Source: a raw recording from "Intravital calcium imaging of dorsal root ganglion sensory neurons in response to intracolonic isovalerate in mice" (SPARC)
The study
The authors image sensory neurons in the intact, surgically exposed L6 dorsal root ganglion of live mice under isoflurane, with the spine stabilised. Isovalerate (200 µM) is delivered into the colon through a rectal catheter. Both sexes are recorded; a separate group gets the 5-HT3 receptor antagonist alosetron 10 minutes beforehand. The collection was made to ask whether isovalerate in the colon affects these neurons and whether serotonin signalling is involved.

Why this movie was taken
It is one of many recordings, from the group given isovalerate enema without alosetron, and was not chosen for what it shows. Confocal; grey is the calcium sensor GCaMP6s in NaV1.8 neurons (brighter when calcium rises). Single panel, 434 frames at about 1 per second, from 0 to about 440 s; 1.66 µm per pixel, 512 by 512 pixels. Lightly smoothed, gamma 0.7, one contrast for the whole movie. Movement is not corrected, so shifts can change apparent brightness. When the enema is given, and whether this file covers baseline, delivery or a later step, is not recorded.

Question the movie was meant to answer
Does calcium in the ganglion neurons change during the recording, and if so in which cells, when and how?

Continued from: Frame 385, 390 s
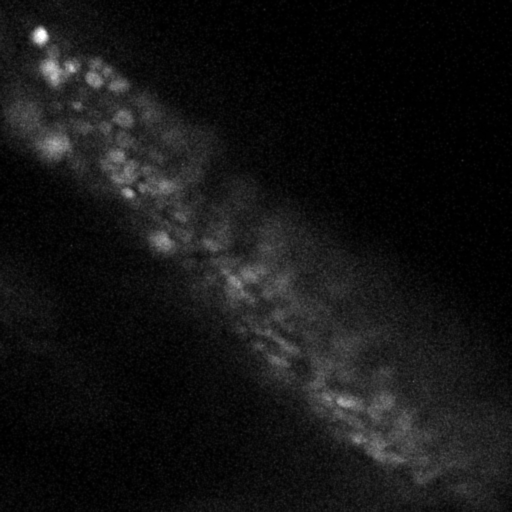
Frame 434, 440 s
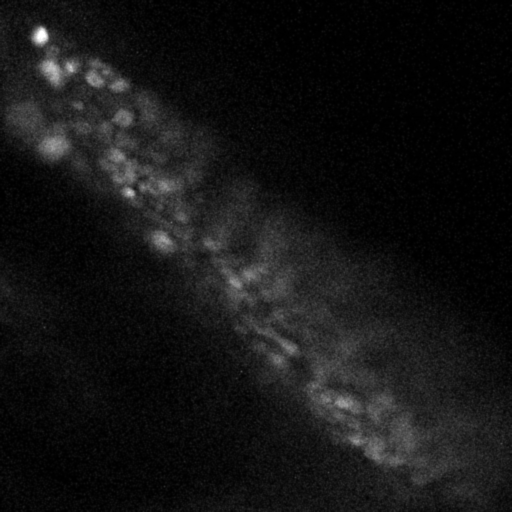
The ganglion ends the recording mostly quiet, but not silent. A small profile between the teardrop-shaped neuron and the far-end group jumps at 431 s to about twice its resting signal and decays over some 5 s, a typical brief calcium transient. It is not the round soma, which lies about 40 µm farther on and stays at rest. The teardrop's body rises with it at 431-432 s and is back at rest by 435 s, so a few spikes probably occurred in both at once, perhaps from a shared input; it stays far below its earlier peaks. The profile beside the teardrop's process fires at 422 s, and the regularly pulsing far-end profile at 412 and 428 s. The teardrop's reduced bursting therefore continues, without proof that its drive has ended.

The small spot in the crowded cluster is still bright, though about a third dimmer than at 0 s, which favours high expression or sustained calcium. Of the brightest somata, one holds its level, while the large one at the ganglion's edge has lost about 60% and a small one near the tip about three quarters. Most neighbours changed far less, so uniform bleaching cannot explain this; slowly falling calcium or drift in depth could. Large calcium changes stayed confined to a minority of neurons and became rare after about 240 s; with no enema time, their cause remains open.

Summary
NaV1.8 sensory neurons fire when their endings or membranes are excited. Spikes reaching the soma admit calcium, which GCaMP6s reports, and pumps and buffers then clear it. Here a minority of neurons, about 20 clear sources, showed such changes. The teardrop-shaped cell burst repeatedly from 4 to 107 s, discharged for 10 s from 134 s, and burst again at 154, 165, 192-201 and 218-234 s; afterwards it made only a half-sized transient at 321 s and a weak one at 431 s. The compact profile peaked at 71 and 77-79 s. The round soma, the soma beyond it and one lobe of the blurred profile formed a loose group, active together or in close sequence at 16, 70-77 and 228 s; the two somata also fired together at 126 s.

In the crowded cluster a larger soma held a calcium plateau from 54 to 80 s and fired briefly until 150 s, while a small soma brilliant at 0 s had dimmed by 28 s. One brightest soma held its level, but the large one at the ganglion's edge lost about 60% and a small one near the tip about three quarters, through falling calcium or drift in depth.

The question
Calcium does change, in a minority of neurons, mostly as transients with fast rises and decays over seconds, with a few plateaus of 10-30 s. Movement is not the cause: sideways shifts are about 1 µm, repeat every 2-3 s and hardly correlate with the teardrop's signal. Among 20 sources followed in every frame, activity stays high to about 240 s and then falls to roughly a third. Depth changes leave the weakest events uncertain. Another recording of the same field in this mouse shows several of the same cells firing close together before the teardrop again falls quiet, so this is a recurring pattern, and one ganglion from an alosetron-treated mouse also shows scattered transients. Without the enema's timing or the cells' targets, the movie cannot link activity to isovalerate, serotonin or the colon.

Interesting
1. The teardrop neuron bursts in runs about 5 s apart, then nearly stops after 234 s. I am confident of both. Drive may have waned, or sodium-channel inactivation and sodium build-up lowered its excitability, as proposed for prolonged C-fibre firing [PMC5012686]. Blocking the nerve peripherally would separate peripheral from intrinsic drive, as lidocaine did for spontaneous firing in inflamed mice [PMC11017743].

2. The round soma and its partners fire together more often than random shifts of their traces predict, and do so again in the other recording. They may share an afferent input, be coupled through satellite glia, whose coupling increases in colonic inflammation [PMC4602093], or sense vessel movement, which drives clustered firing in nerve-injured ganglia [PMC12140901]. Confidence is moderate for the grouping, low for the cause. Faster imaging, a gap-junction blocker and a vessel label would test this.

3. Two dim profiles, one at the far end and one beside the teardrop's process, make small transients every 15-40 s or so, largely independent of the group and continuing after it quietens. They may be pacemaker-like neurons or follow a slow rhythm such as vasomotion or gut movement. I am confident of the pulsing, not of its cause. Recording blood flow and colonic pressure alongside would test this.

